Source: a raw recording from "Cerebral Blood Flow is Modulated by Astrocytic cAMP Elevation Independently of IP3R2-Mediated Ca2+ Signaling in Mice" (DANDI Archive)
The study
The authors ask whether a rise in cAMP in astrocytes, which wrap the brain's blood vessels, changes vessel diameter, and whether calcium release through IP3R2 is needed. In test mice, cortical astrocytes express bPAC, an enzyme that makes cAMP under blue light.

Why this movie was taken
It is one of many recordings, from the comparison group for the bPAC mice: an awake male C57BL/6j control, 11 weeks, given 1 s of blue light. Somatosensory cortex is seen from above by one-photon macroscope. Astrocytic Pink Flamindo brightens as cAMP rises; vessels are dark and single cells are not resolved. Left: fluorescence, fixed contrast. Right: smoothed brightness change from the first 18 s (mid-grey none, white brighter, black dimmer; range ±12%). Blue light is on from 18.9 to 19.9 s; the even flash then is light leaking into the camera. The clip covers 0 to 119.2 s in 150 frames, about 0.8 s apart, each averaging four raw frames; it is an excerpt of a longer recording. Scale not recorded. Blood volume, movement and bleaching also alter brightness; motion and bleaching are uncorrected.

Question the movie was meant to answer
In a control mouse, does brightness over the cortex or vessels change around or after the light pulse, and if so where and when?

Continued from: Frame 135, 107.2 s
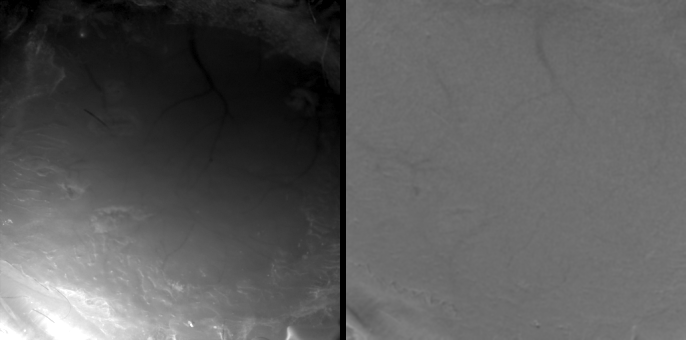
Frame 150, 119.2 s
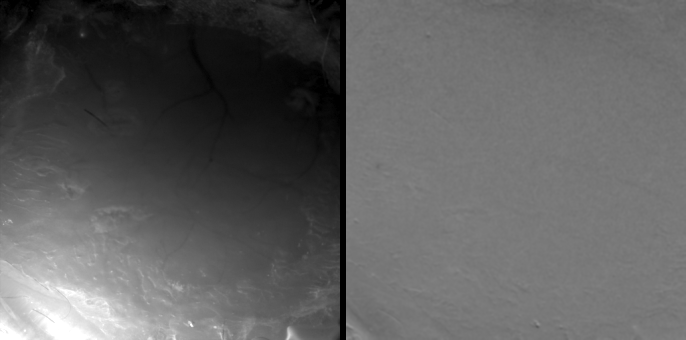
The vessels drain and refill twice more, and the record closes as they empty from a filling almost as strong as that at 107.2 s. The widespread filling at 107.2 to 108.0 s is mostly gone by 108.8 s. The trunk and finer opposite vessel darken again at 111.2 s, weaken to faint traces by 113.6 s, then fill from 115.2 s to a peak at 117.6 s and are near neutral at 119.2 s, only 1.6 s later. The branching lower vessels darken only weakly in these later fillings. With no displacement of fixed features and no matching debris-strand trace, fluctuating smooth muscle tone remains likelier than movement.

The cortex dims and brightens with the vessels, dimmest at 117.6 s, about 2% below its average, and finishing slightly below it. Blood volume explains the swings; slight bleaching could explain the remainder.

Overall, astrocytes show no detectable cAMP response to light. Vessels were often fuller afterwards, some of them beyond any filling seen before the pulse, but intermittently and for far longer than the pulse would predict, so this single recording does not establish a light-evoked dilation.

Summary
Astrocytes contact cortical vessels through their endfeet and could influence smooth muscle tone through cAMP, which Pink Flamindo reports. Haemoglobin absorbs light, so fuller vessels and capillaries also dim this signal. Before the light, the vessels filled and emptied spontaneously: they were fuller at 0.8 and 8 to 9 s, and emptier near 4 to 5, 11 to 12 and 17.6 to 18.4 s. Smooth muscle vasomotion probably drove this; a small brain movement around 16.8 s explains only a minor part of the vessel traces.

The flash at 19.2 s was mainly leaked light, and most of the excess was gone by 20.8 s. The vessels were probably already refilling at 20.0 s. They then filled in surges from 25.6 s and stayed fuller until about 47 s. They emptied at 51.2 and 60.8 s, each time refilling within about 2.4 s, and continued to swing. They emptied again at 74.4 s, just before a second brain movement, were fuller from about 85 to 101 s, and filled strongly at 107.2 and 117.6 s before the record closed near neutral at 119.2 s. The cortex often dimmed and brightened in step with the vessels.

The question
The movie answers this partly. Brightness over the cortex and vessels does change after the pulse, but no change can be assigned to it. The flash at 19.2 s is leakage. From 21.6 to 27.2 s the cortex stays within about 1% of its average, mostly just above it, inside its earlier swings, and no later local or sustained brightening appears. In a bPAC mouse given the same 1 s pulse, Pink Flamindo was still about 19% above baseline in the first frames after the light and took over a minute to fall by half, so a response of that size is absent here. A small rise could be hidden by added blood or, briefly, by the leak, and a fall by bleaching.

The trunk, its side branch and the finer opposite vessel darken from 25.6 s, consistent with filling. The trunk near its fork and the opposite vessel become darker than at any time before the light; the upper trunk at first does not. Blue light alone can dilate arterioles in mice without light-sensitive proteins (PMC5290324), so this cannot be dismissed. However, a second awake trial in this mouse and trials in two other awake controls show no consistent vessel darkening after the pulse, and the vessels here also swing widely before it. Repeated trials with no-light controls are needed.

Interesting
1. Vessel blood content swings without light, about every 6 to 8 s at first and less regularly later. The trunk's profile also becomes slightly narrower when it pales, as real emptying predicts and blur does not. Vasomotion in awake mice occupies about 0.05 to 0.25 Hz and comes in bursts (PMC12361817). I am fairly confident of the swings, but not of a fixed rhythm. Longer light-free recordings with measured vessel diameter would test it.

2. Vessels empty around both clear brain movements (16.8 and 75.2 s), the second time one frame before the shift is visible. Noradrenaline-driven constriction is one possibility; draining and meningeal veins losing blood at the start of running, as seen in other mice (PMC11931294), is another. The later fillings, 9 to 14 s after movement, are too late for the arterial peak about 3 s after running begins in that study. Confidence is low, with two events. Tracking locomotion and pupil size alongside a noradrenaline sensor would test it.

3. Vessel segments do not fill together. After the light and again from 80 s, the finer opposite vessel and the trunk near its fork fill before the upper trunk, whereas at 0.0 s the whole trunk is dark. Local smooth muscle control, spread of dilation along the tree, or mixed arteries and veins could explain this, although uneven brightening near the margin may mask early filling of the upper trunk. Confidence is moderate. Two-photon imaging of diameter and flow, with arteries labelled, would separate these.

